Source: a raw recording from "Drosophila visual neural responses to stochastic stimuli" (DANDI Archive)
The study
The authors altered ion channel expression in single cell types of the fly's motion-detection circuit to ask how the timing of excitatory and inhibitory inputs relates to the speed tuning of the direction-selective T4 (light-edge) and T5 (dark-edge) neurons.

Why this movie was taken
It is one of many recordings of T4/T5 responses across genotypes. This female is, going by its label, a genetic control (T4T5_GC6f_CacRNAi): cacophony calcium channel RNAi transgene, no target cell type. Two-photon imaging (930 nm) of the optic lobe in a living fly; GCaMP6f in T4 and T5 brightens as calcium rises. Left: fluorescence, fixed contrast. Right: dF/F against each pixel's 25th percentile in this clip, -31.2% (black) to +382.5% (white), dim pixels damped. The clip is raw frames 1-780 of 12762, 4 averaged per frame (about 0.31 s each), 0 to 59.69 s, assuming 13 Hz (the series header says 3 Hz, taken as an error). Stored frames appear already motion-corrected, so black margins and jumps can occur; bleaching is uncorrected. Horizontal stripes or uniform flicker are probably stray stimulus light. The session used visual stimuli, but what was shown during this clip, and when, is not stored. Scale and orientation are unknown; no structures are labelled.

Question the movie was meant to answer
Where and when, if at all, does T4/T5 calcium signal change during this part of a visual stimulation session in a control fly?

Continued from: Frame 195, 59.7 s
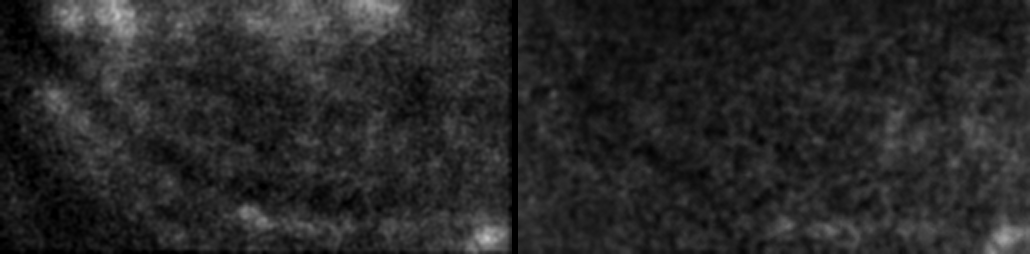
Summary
T4 and T5 neurons compute motion direction by combining excitation and inhibition that arrive with different delays. When motion depolarises them, calcium enters through voltage-gated channels and GCaMP6f brightens. Here the population rested near baseline (0 s, 19.7 s) between brief episodes, apart from weak local flickers at one outer-band stretch (7.4 s and about 18 to 21 s). A first wave (about 9 to 13 s, the sweep itself from 10.8 s) and a second (about 22.8 to 26.5 s) started at the outer band's densely labelled end and ran along its outer side. A third (about 33 to 36.6 s) and a fourth (about 45 to 49 s; 47.1 s) travelled the opposite way along the band's inner side. Deeper processes responded in all four. The stray light rose with waves one and three and fell with, or towards the end of, waves two and four, so the drivers were probably light and dark edges in alternation, each pair crossing in one direction. A fifth response began with a third rise in light (59.7 s). Most stretches dimmed within about a second, consistent with calcium entry ending and clearance following.

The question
The movie answers much of this. T4/T5 calcium changes in four completed episodes beginning near 9, 21.5 to 22.8, 33 and 45 s, with a fifth from about 58.5 s. Activity lies in the outer band and a deeper zone: near rest at 0 and 19.7 s, late in the second wave at 25.2 s, strong in both at 47.1 s, and mainly at the band's far end at 59.7 s. Travelling hand-offs, the match to the light changes, and the same light sequence in other recordings favour visual drive over movement or spontaneous activity. Waves one and three are probably mainly T4, two and four mainly T5. The fronts advanced along the band at similar speeds, within about 15%, for both directions and both light changes. Stimulus direction, speed and layer identity are not stored, so speed tuning cannot be measured. Absolute times depend on the assumed 13 Hz.

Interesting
1. Opposite waves used different strips of the outer band: the first two overlapped closely, the last two overlapped closely, and the pairs hardly overlapped. This fits neighbouring lobula plate layers with opposite preferences, as known from other work [PMC7069908], each receiving both T4 and T5. The bright resting spot lies on the inner strip and responded strongly only in waves three and four. The separation is fairly certain; the layer identity is probable. Logged edge directions and an anatomical stack would test it.

2. A strip beyond the outer band, dark at rest, responded at 12.0 to 12.9 s and 34.5 to 35.1 s, in opposite order, but not in the two waves with falling light. It may be the layer of T4 dendrites in the medulla, where cells of all direction preferences could respond to light edges. The light-only response is clear here but rests on two episodes. T4-specific imaging would decide.

3. After the third wave, a patch at the end the wave moved away from kept rising until 37.2 s, although the band had nearly cleared by 36.6 s. Slow clearance cannot explain a rise, so it probably received new drive. I am fairly sure of the timing and unsure of the source. Mapping receptive fields with small local edges would separate late columns from a different stimulus element.

